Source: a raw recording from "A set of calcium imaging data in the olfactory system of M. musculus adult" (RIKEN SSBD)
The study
Two-photon GCaMP imaging in living adult mice, at several stages of the olfactory system (sensory neurons, their axon terminals in olfactory bulb glomeruli, mitral/tufted cells), comparing activity during nasal airflow and during odors at several dilutions.

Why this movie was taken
It is one odor recording of that collection. The mouse is tracheotomized, with artificial sniffing (inferred, one cycle per 0.6 s). Mitral/tufted cells, inferred to be seen as dendrites in glomeruli, carry GCaMP3 (brighter when calcium rises). Odor: jasmone, 1:100 (from the file name). Onset is not recorded; about 55 s is inferred from signal timing in sampled trials; odor end is unknown. Both panels show the same 509 x 509 µm field. Left: fluorescence. Right: dF/F against the mean of 48-53 s; black no change, red to yellow to white increase, blue to cyan decrease. 88 frames, 0.429 s apart, 39.9-77.3 s of an 81 s recording. A 3-frame running mean blurs timing; single sniffs are not resolved, and fast flicker may be aliasing. Motion and bleaching are uncorrected.

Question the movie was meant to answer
Does mitral/tufted cell calcium change around the inferred odor time, and if so where, in which direction, when and for how long?

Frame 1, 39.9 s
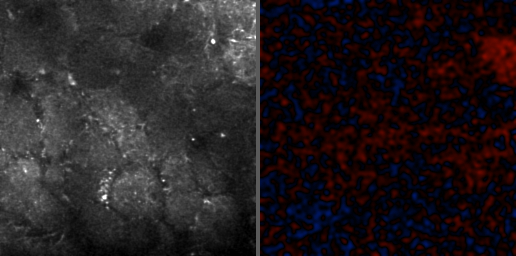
The tissue is the glomerular layer of the mouse olfactory bulb, where axons of sensory neurons sharing one odorant receptor converge on a glomerulus and release glutamate onto the dendritic tufts of mitral and tufted cells. Those dendrites, which probably carry the GCaMP3 here, form rounded patches of neuropil roughly 80-100 µm across, the size of glomeruli, separated by darker borders probably filled by unlabelled juxtaglomerular cells and vessels. The bright puncta along some borders could be labelled processes or autofluorescent deposits.

Calcium enters the tufts through synaptic receptors and voltage-gated channels, while local interneurons restrain both the tufts and the sensory terminals. From other work, airflow alone drives sensory axons in about half of glomeruli (cited in PMC13116878), so an odor may add to or suppress ongoing activity. Jasmone will test which happens in each glomerulus.

At 39.9 s, well before the inferred odor time, most glomeruli sit within a few percent of their 48-53 s reference, so the system is near baseline. The exception is the lower part of the brightly labelled tissue at the field's edge, a compact patch about 70 µm tall where calcium is coherently about 10% higher. The brighter tissue just above it is at reference, so the patch is probably its own glomerulus. It is raised at this same moment in both repeat jasmone recordings, so purely random spontaneous activity is unlikely. Something locked to the recording, such as an earlier airflow change, or slow drift could explain it.

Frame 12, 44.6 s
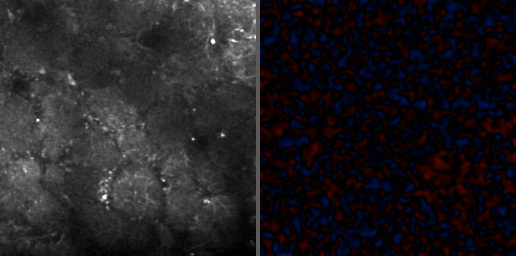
The mitral/tufted network is still in its pre-odor state, with a few glomeruli fluctuating weakly and mostly independently. In the lower edge patch, calcium has fallen back to about its reference level. It got there unevenly, nearly fading by 40.8 s, partly returning around 41.6 and 42.9 s, then disappearing. Bleaching or slow drift alone would not produce these returns, so that explanation for the earlier elevation is weaker. Recurrent tuft activity, perhaps driven by airflow, is plausible, but aliasing of the sniff rhythm could also contribute, so the apparent timing is not a true firing rhythm.

A second glomerulus, beside the sharply bordered round one, is raised by several percent from about 41.2 s and remains faintly so at 44.6 s. A third, near the lower-right corner, rises similarly around 42.0 s and is back at reference by 42.9 s. Each rise fills one glomerulus with its own time course while the round one between them stays flat, so these tufts probably receive their own weak sensory input. The broad, faint dip at 43.8 s reverses within a second and ignores glomerular borders, so it is not clear evidence of inhibition.

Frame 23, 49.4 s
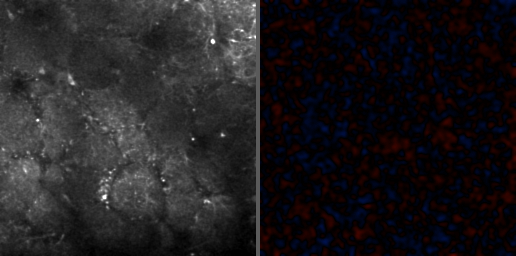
The mitral/tufted network remains at rest before the inferred odor time, with no glomerulus holding a change in calcium. The slight elevation beside the sharply bordered round glomerulus is gone by 45.5 s. Similarly weak rises then appear elsewhere: again in the lower-right glomerulus at 46.3-46.8 s, and faintly along the whole bright edge at 47.6 s, each fading within about a second. The glomerulus directly above the round one dips at 48.5 s and is back near reference by 49.4 s.

Some of these changes ignore glomerular borders and may be noise or sniff aliasing. The lower-right glomerulus, however, has now risen twice within the same outline, which suits weak spontaneous or airflow-driven input to particular tufts better than noise would. At a few percent, that input is still small. From 48 s the tissue is also being compared with a reference that includes these same moments, so some of the calm at 49.4 s is built in.

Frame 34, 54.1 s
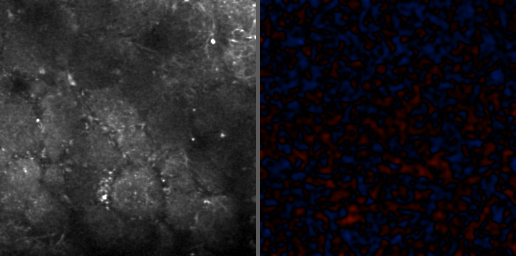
The mitral/tufted network still shows no clear odor response at 54.1 s, just before the inferred onset. Weak calcium rises keep moving between glomeruli: one of the left-hand glomeruli at 50.2-50.6 s, then the punctate central one at 51.9 s, each gone by the next moments. From 51.9 to 53.2 s much of the field, including the bright edge, dips slightly. That dip ignores most glomerular borders and reverses, so bleaching and inhibition of particular tufts explain it poorly; a brief field-wide brightness or focus change is likelier. The lower edge patch dips most, by about 5% at 52.8 s, so a local drop in its input may add to this.

Two places deserve watching. The glomerulus beside the round one, active earlier, is faintly raised at 51.9 s and again at 54.1 s, although the last rise also runs along the round glomerulus's border. Dim tissue below the bright puncta rises to about 7% around 53.7 s and is still raised at 54.1 s, though low baseline fluorescence exaggerates dF/F there. Weak recurrent input is plausible at both, since the rises keep to one place, but neither exceeds earlier fluctuations.

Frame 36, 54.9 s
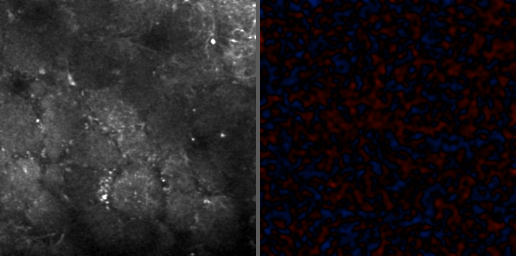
The mitral/tufted network still shows no glomerulus-specific odor response at 54.9 s, right at the inferred onset. Neither place I was watching kept its calcium rise: the dim tissue below the bright puncta had mostly faded by 54.5 s, and the glomerulus beside the round one is back near reference by 54.9 s. Both were therefore probably ordinary fluctuation or movement rather than the start of a response.

By 54.9 s a faint rise spans the punctate central glomerulus and the dim tissue beside it, with a slight dip just below. These bands cross glomerular borders. Because the laser scans the tissue line by line, a small movement or sniff-linked brightness change during part of a scan could produce them, so they are weak evidence for tuft excitation or inhibition. The bright edge glomerulus also moves from slightly below to slightly above reference, within its earlier range. If jasmone has just arrived, receptor transduction, synaptic drive and GCaMP3's own rise time could still delay a visible signal.

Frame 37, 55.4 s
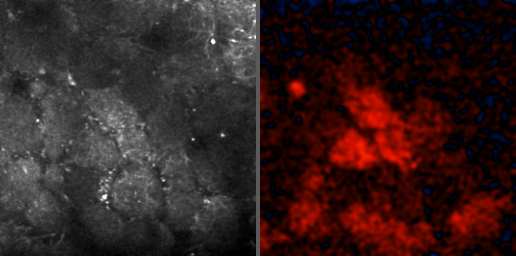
The odor response has probably begun: within one 0.43 s step, the mitral/tufted tufts of several glomeruli raise their calcium together. The punctate central glomerulus and two neighbours below it rise most, separated by thin quiet borders. Weaker rises fill glomeruli at lower left, below the round one and near the lower-right edge. The round glomerulus between them stays near reference, as does the bright edge glomerulus, and the bright puncta do not flare.

That patchwork, well beyond the earlier flicker, argues against movement or a general brightness change. Jasmone probably activates several receptor types at 1:100, so their axons release glutamate onto these tufts and calcium enters through synaptic receptors and voltage-gated channels. A small spot about 30 µm across, at upper left, could be a tufted cell body or a sliver of glomerulus.

Averaging hides which glomerulus led, and the faint dip at the top edge is not convincing inhibition.

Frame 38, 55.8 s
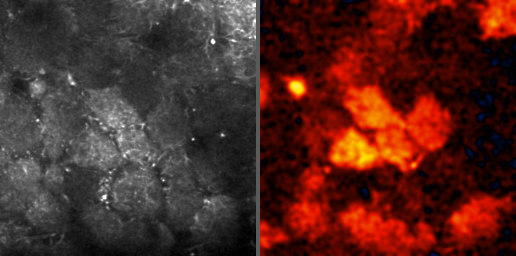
The odor response is now strengthening and recruiting more glomeruli. Calcium climbs in the punctate central glomerulus and the two below it, most in the left one of the pair. Continued glutamate release with each sniff, plus GCaMP3's slow rise, probably builds this signal, though the running mean also stretches a fast onset.

The dim glomerulus on their right, only weakly raised at 55.4 s, now fills to a sharp border. It lies at similar scan lines to the punctate one, so its lag probably reflects weaker or later drive. The upper edge glomerulus and tissue along the top also rise, while the lower edge patch that was raised at 39.9 s stays at reference, which supports reading the two as separate glomeruli. The delay along the top is less certain, because those lines are scanned earlier in each frame; the earlier dip there was not sustained inhibition.

Lower glomeruli gain less, and the round one rises only about 10%, as surrounding quiet tissue does, so recruitment remains selective. The small spot at upper left matches a compact rounded body that brightens in raw fluorescence, so it is a real structure. It spans nearly 40 µm, wider than a single tufted cell body, so a small or obliquely cut glomerulus is likelier.

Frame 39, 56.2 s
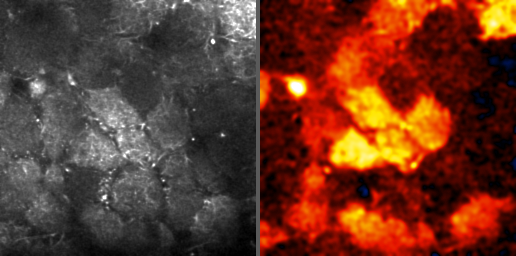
The odor response is still growing, and the later-recruited tufts are catching up. The bright edge glomerulus and the dim one right of the pair make large gains, so the right one now approaches the punctate glomerulus, and its outline stands out in raw fluorescence. Above the punctate glomerulus, an elongated region that was barely raised now fills in up toward the active tissue at the top edge. These tufts probably receive weaker or later receptor input that builds over successive sniffs, although GCaMP3's lag and the running mean would also spread out a fast onset.

The lower glomeruli gain less. The round glomerulus, the dark tissue above the right one and much of the right side stay low, so this is not a general brightness change. That quiet could mean little receptor input or local inhibition balancing it; there is no clear suppression. Small dim gaps stay fixed inside the left and punctate glomeruli, probably unlabelled cells or capillaries among the active dendrites.

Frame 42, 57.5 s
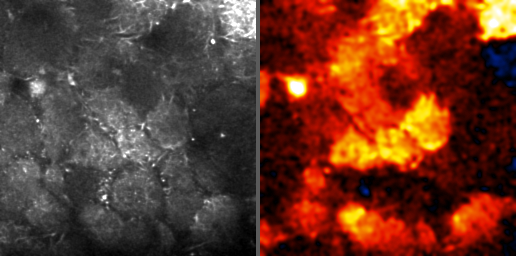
The tufts are now diverging: the punctate central glomerulus, among the first to respond, has lost half of its peak calcium while later-recruited ones hold better. It keeps its peak until 56.7 s, then drops steeply through 57.1 and 57.5 s, dimming in raw fluorescence too. The left of the pair and a glomerulus cut off by the left edge of the field each lose about a third. The dim right glomerulus has lost only about a tenth, and the upper edge glomerulus has levelled off near its peak. Bleaching or loss of odor everywhere would not split neighbours this way. Given GCaMP3's slow decay, excitation of the punctate tufts probably fell sharply, through adaptation of strongly driven sensory neurons or inhibition of their terminals and the tufts by periglomerular cells.

The lower edge patch, raised at 39.9 s, dips below reference at 57.1 s and more widely at 57.5 s, by about 5%. It is compact and growing, and tissue scanned at the same moment does not dip, making it the first credible candidate for suppression. Inhibition from neighbouring active circuits is possible, but the dip is still within the patch's earlier fluctuations.

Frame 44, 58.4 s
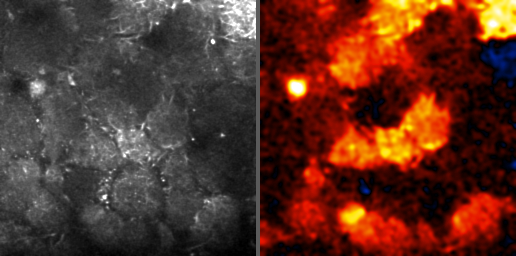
The punctate central glomerulus has now shut off almost completely while most of its neighbours stay active. Its tuft calcium keeps falling through 58.0 s and by 58.4 s is about at reference, with a few specks just below, and its raw fluorescence has dimmed too. That is peak to baseline in about 1.7 s, fast enough to suggest that its excitation nearly stopped and GCaMP3 simply decayed. The glomerulus cut off by the left edge is shutting off almost as fast, from about 60% at peak to 12% above reference. The fibre-rich member of the pair hardly declines, and the left member and the dim right glomerulus lose about a fifth, so they probably still receive odor drive. The loss stops at glomerular borders, leaving the elongated region above with a clear lower edge.

Receptor adaptation could end the excitation, as could periglomerular inhibition of these tufts or their sensory terminals. The few specks do not yet show suppression below rest, which would favour inhibition.

The dip in the lower edge patch holds its place throughout. Labelled structures in the field stay aligned to within about half a micrometre, so a lateral tissue shift is an unlikely cause and sustained suppression more plausible.

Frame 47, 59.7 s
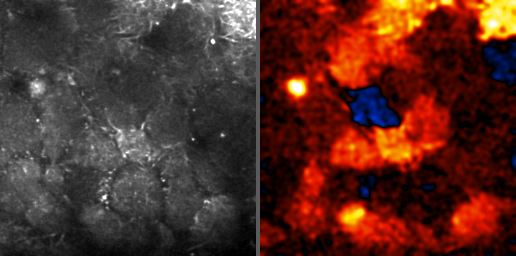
The punctate central glomerulus has moved from shut-off to suppression: its tuft calcium falls below reference across much of the glomerulus at 58.8 s, fills nearly to its borders by 59.2 s and reaches about 8% below at 59.7 s. Decay of GCaMP3 after excitation ends should only return the signal to rest, so these tufts have probably lost calcium entry that was present before the odor. Periglomerular inhibition of the tufts or their sensory terminals could do this. So could adapted sensory neurons no longer delivering airflow drive, or an after-hyperpolarization. Adjoining tufts remain active up to its edge, and both repeat recordings show the same glomerulus crossing below rest at 58.8-59.2 s, so movement or bleaching is unlikely. The glomerulus at the left edge has shut off too, but is so far only back at rest.

The dim right glomerulus continues a steady fall that began about 57 s and has lost more than half of its peak, dimming in raw fluorescence too, with its lower rim lagging; the pair and the elongated region decline less. The upper edge glomerulus and upper-left spot remain high, so odor drive probably persists. The dip in the lower edge patch persists without clearly deepening.

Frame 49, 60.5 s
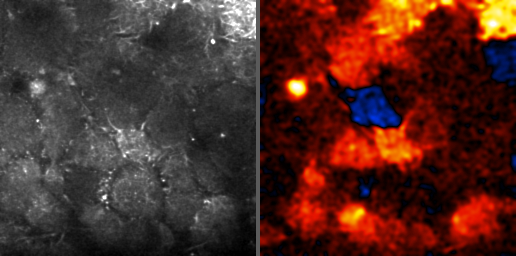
The dim right glomerulus is now losing the last of its odor response, about two seconds after its upper-left neighbour and the left-edge glomerulus. Its tuft calcium keeps falling through 60.1 s, with the interior leading the lower rim, and by 60.5 s less than a fifth of its peak remains. A thin active strand remains on its near side and matches a bright process rising from the fibre-rich glomerulus of the pair, so it probably belongs to those still-driven dendrites. The pair declines only slightly and the upper edge glomerulus stays high, so jasmone is probably still present and shut-off is set glomerulus by glomerulus, by receptor adaptation or periglomerular inhibition.

The suppressed punctate glomerulus keeps sinking, from about 8% below reference at 59.7 s to 12% at 60.5 s, so its loss of drive is still developing rather than settled. Its brightly textured neuropil at rest was more than twice as bright as that of the right glomerulus, so a low baseline does not explain its dip; it had resting signal to lose. Whether the right glomerulus also goes below rest will show if suppression regularly follows excitation here.

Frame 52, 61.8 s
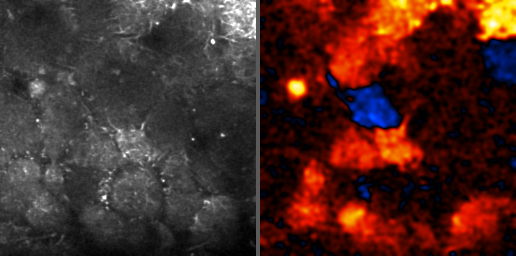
The dim right glomerulus has almost finished losing its odor response, and so far it is settling at rest rather than going below it. Its remaining tuft signal and lower rim fade to under 10% by 61.0 s, and by 61.8 s it is no brighter than the quiet tissue around it, with only a small quiet patch on its near side and no coherent suppression. The punctate glomerulus fell below reference within about half a second of reaching it, so suppression does not follow excitation at the same pace here. Perhaps the right tufts had less airflow-driven calcium to lose, or receive weaker inhibition.

In the punctate glomerulus, calcium has sunk to about 14% below reference, so inhibition or loss of baseline drive continues. The process from the fibre-rich glomerulus stays active at its base, supporting its assignment there, while its far end fades. The pair, upper edge glomerulus and lower glomeruli decline only slowly, probably balancing continued drive against adaptation. The dip in the lower edge patch weakens at 61.0 s and returns, so its depth is unreliable, though its place persists.

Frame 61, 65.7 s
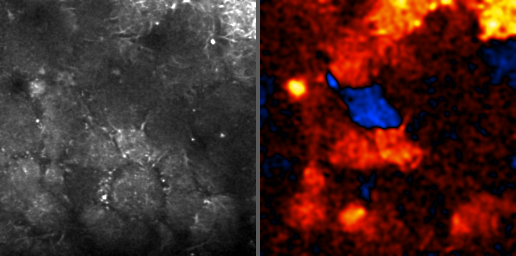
The mitral/tufted network has settled into a slowly relaxing plateau: no new glomerulus joins, and none of the active ones switches off. The upper edge glomerulus, the upper-left spot and the core of the glomerulus below the round one stay high for about four seconds, so jasmone is probably still driving them, since GCaMP3 would decay noticeably in that time without fresh calcium entry. The fibre-rich glomerulus, the elongated region and the lower-right glomerulus fade modestly, as mild receptor adaptation would produce. The unresponsive round glomerulus keeps its brightness, so bleaching contributes little.

Suppression holds steady in the punctate glomerulus at about 15% below reference, for over six seconds now. That favours sustained inhibition or lost baseline drive over a brief after-hyperpolarization. The right glomerulus still shows no coherent suppression. The dip in the lower edge patch weakens a little after 64 s but stays in place, so inhibition there may be fluctuating. A small dip overlying the bright puncta beside the round glomerulus has persisted since the response began; it is weak in one repeat recording and absent at this time in the other, so it is not a reliable response.

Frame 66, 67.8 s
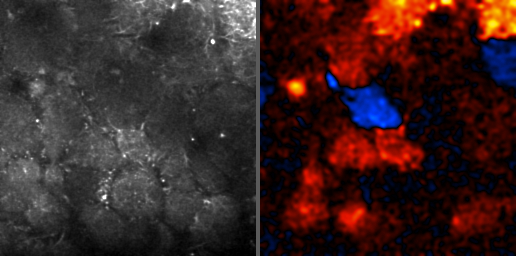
The active tufts are now losing calcium together, unlike the earlier glomerulus-by-glomerulus shut-offs. The pair, the elongated region and the lower glomeruli fade gradually. The upper edge glomerulus and the upper-left spot, which had held steady, mostly keep their level until about 67.4 s and drop visibly at 67.8 s. Odor drive may be starting to fall, either because jasmone is leaving or because adaptation is deepening. Both repeat recordings begin to drop at the same moment, which suits a scheduled end of the odor better than adaptation. Quiet tissue around the active glomeruli also slips back toward reference. It had gained a few percent during the response, so this probably reflects fading out-of-focus activity rather than a field-wide brightness change; the quiet right side does not dim. Specks below reference in the right glomerulus are therefore not convincing suppression.

The punctate glomerulus stays suppressed to its borders and has sunk further, to about 20% below reference. If odor is ending, its inhibition or loss of baseline drive has not yet been relieved.

The dip in the lower edge patch is again deeper and wider at 67.8 s; fluctuating inhibition is possible.

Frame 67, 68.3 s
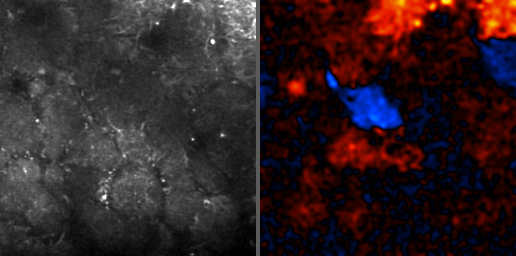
The odor response is now collapsing across the lower glomeruli, with most of their remaining tuft calcium lost in one step. The glomerulus below the round one, lower-left and lower-right tufts fall close to rest, and the upper-left spot drops by about half. In the fibre-rich glomerulus the interior falls most, leaving a weakly active rim, while its left partner declines less. This near-simultaneous loss favours jasmone leaving over separate adaptation in each glomerulus, so glutamate release is probably falling.

The strongly active tissue along the top edge hardly changes and the upper edge glomerulus dims only modestly; they are scanned earlier in each frame and may simply lag. Quiet tissue among the lower glomeruli settles back to about reference, as expected once diffuse signal from its neighbours fades. The round glomerulus keeps its fine structure and position, so there is no sign that a focus shift exaggerates the fall.

The punctate glomerulus stays fully suppressed: its inhibition or lost drive has not yet lifted.

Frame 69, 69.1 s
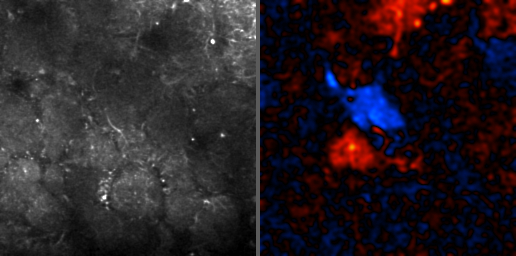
The odor response now ends in most of the remaining tufts, including the upper edge glomerulus, which loses much of its calcium by 69.1 s, so its earlier persistence was mainly a lag. The upper-left spot fades almost to rest by 68.7-69.1 s, and the elongated and lower-right tufts approach rest. Glutamate release is probably falling across receptor types as jasmone leaves, roughly 13 s after the response began; the collapse has the same timing in both repeat recordings.

The left member of the pair holds its calcium, particularly in its core, while the fibre-rich partner keeps only part of its rim. The left member's receptor may be sensitive enough to respond to residual odor. The tissue along the top also declines more slowly, leaving a thin, probably dendritic process conspicuous. A curved process at the fibre-rich glomerulus's upper border also stays bright as its neuropil darkens. It appears in the same place in both repeats, so it is probably a dendrite that keeps its calcium longer than the surrounding tufts, rather than a movement artefact.

The punctate glomerulus stays strongly suppressed, outlasting most of the excitation. The dip in the lower edge patch weakens as its upper neighbour falls, consistent with easing lateral inhibition, though its past fluctuations urge caution.

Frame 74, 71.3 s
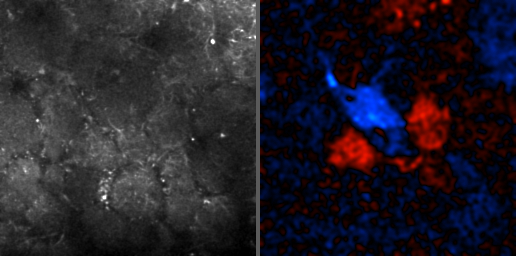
The dim right glomerulus, silenced since about 61 s, switches back on as the rest of the odor response fades. Its tuft calcium starts rising at 70.0 s, fills to the glomerular border by 70.9 s and brightens further by 71.3 s, also visible in raw fluorescence. This rebound follows the general collapse by nearly two seconds, and both repeat recordings show it starting within half a second of the same time, so it is probably an off-response. Such responses are rare in other recordings, about 2% of responding glomerular regions (PMC3578271). Periglomerular inhibition may be lifting, or sensory neurons silenced by strong jasmone may fire again as concentration falls. Simple loss of odor drive would not reactivate these tufts.

Its suppressed punctate neighbour shows no rebound, and the low signal now reaches into the fibre-rich glomerulus's interior. The left pair member holds nearly steady. The round glomerulus keeps its structure and brightness, so a focus shift is an unlikely cause of these opposite changes.

The upper edge glomerulus sinks about 6% below reference, and the dip in the patch beneath it persists although its neighbour's excitation has ended, which weakens lateral inhibition from that neighbour as its cause.

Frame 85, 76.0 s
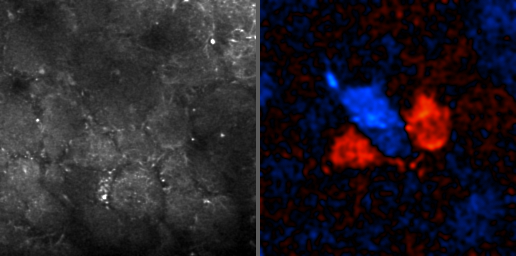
The network is settling into opposing, lasting post-odor states in neighbouring glomeruli. The right glomerulus's rebound strengthens until about 73 s, to roughly a third of its odor peak, then holds, brightest along its lower rim. Six seconds after it began, this needs continued calcium entry, beyond a brief release from inhibition. One guess is that its receptor is sensitive enough for residual jasmone to drive it, while the higher concentration had pushed its sensory neurons into depolarization block or recruited strong inhibition. In awake mice nearly half of mitral/tufted glomeruli respond less once concentration passes an optimum, most of all the sensitive ones (PMC11908152).

The punctate glomerulus, which shut off earlier, does not recover; it might still be blocked or inhibited. The fibre-rich glomerulus joins it more weakly: its last interior islands of calcium vanish by 73.0 s, leaving it about 10% below reference to a sharp border, although a thin strand along its lower edge stays active. The left pair member regains a little calcium around 72-74 s and then eases back.

The top tissue fades nearly to rest. The upper edge and lower-right glomeruli stay 5-9% below reference. The unresponsive round glomerulus has lost at most 2% and both repeats show the same dips, so weak post-odor suppression is likelier than bleaching.

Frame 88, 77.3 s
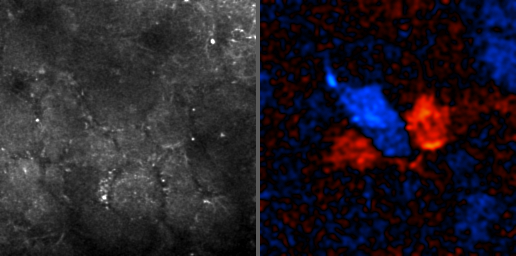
The opposing post-odor states persist to the end of the movie, though the left pair member is now losing its hold. Its tuft calcium weakens after 76.4 s and most clearly at 77.3 s, when its outer parts go patchy. The same glomerulus is also down at this time in both repeat recordings, so residual drive is probably waning there. The right glomerulus keeps its rebound, brightest along its lower rim, over seven seconds after it began, so calcium entry must be continuing.

The punctate glomerulus stays about 21% below reference, more than 18 s after dropping there. The fibre-rich one sits about 12% below, roughly half as deep. Lasting inhibition or lost airflow-driven input could explain both, but no recovery is seen to separate them. The unresponsive round glomerulus is within 2% of reference and nothing has moved laterally by more than about half a micrometre, so bleaching or drift adds little.

The deeper dip along the bright edge, strongest in the lower patch, and the faint rise right of the rebound are weak, uneven bands, possibly sniff aliasing. Jasmone exposure was thus followed by excitation, suppression and rebound that differ by glomerulus and outlast the main response.

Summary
Sensory axons sharing one receptor excite the mitral/tufted dendrites of a glomerulus, while local interneurons restrain both. Before 55 s only weak fluctuations appeared, some recurring in the same glomeruli. At 55.4 s several glomeruli raised their calcium together, and more joined by 56.2 s, probably as jasmone drove several receptor types. The punctate central glomerulus peaked at about 70% by 56.7 s, reached rest at 58.4 s and fell below it from 58.8 s, slowly deepening to about 21% below. A glomerulus cut by the left edge shut off by about 59 s, and the dim right one declined steadily to rest by about 62 s. Others held a slowly fading plateau until a near-synchronous fall at 67.8-69.1 s, probably odor offset. The right glomerulus then rebounded from 70.0 s to about a third of its peak, the fibre-rich one settled below rest by 73 s, and these states lasted to 77.3 s.

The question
Yes: calcium changes selectively around the inferred odor time. Increases begin at 55.4 s in the central, lower and upper-left structures, then along the top edge, where the earlier scan lines make the lag uncertain, and mostly end by 69.1 s (compare 59.7 and 67.8 s). Decreases hold in the punctate glomerulus from 58.8 s to the end, and more weakly, at 5-10%, in the lower edge patch from about 57.5 s. The round glomerulus stays near rest, and the right one is active again from 70.0 s (77.3 s).

The two repeat jasmone recordings of this field show the same onset to within about half a second, the same early suppression of the punctate glomerulus, the same collapse near 68 s and the same rebound near 70 s. The pattern is therefore locked to the stimulus schedule. Lateral drift is about half a micrometre at most and the round glomerulus ends within 2% of reference, so movement and bleaching cannot make the main changes. Still open are the true odor times, the end of the late states, and whether jasmone itself or an accompanying airflow change is the cause, since no blank trial was compared.

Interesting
1. Suppression strikes glomeruli with signs of resting activity: the punctate one, bright and textured at rest, and the lower edge patch, elevated at 39.9 s in all three recordings. Jasmone may remove airflow-driven input. If the file numbers give the recording order, the punctate glomerulus recovers most of its brightness before the next trial, so suppression is long but reversible. Moderately sure for the first, less for the second. Test: compare airflow on and off, image sensory terminals alongside the tufts, and block GABA receptors.

2. The right glomerulus is excited, silenced, then active for over seven seconds after the general fall, in every repeat; in one it dips slightly below rest before rebounding. High concentration may block its sensory neurons or recruit inhibition, with residual odor driving it later. Many mitral/tufted glomeruli do respond less above an optimal concentration (PMC11908152). The rebound is convincing, its cause a guess. Test: a dilution series with measured odor concentration, imaging the terminals.

3. A small, bright structure at the upper-left tip of the punctate glomerulus brightens with it by about 40%, then sinks to about 25% below reference, forming a tail in dF/F at 67.8 and 77.3 s. It follows more slowly, crossing rest about two seconds later, and does so in all three recordings, so focus drift is unlikely. It could be a connected dendrite or tufted cell body sharing the suppression. Moderately sure of the change, not of the connection. Test: a z-stack and single-cell dye filling.

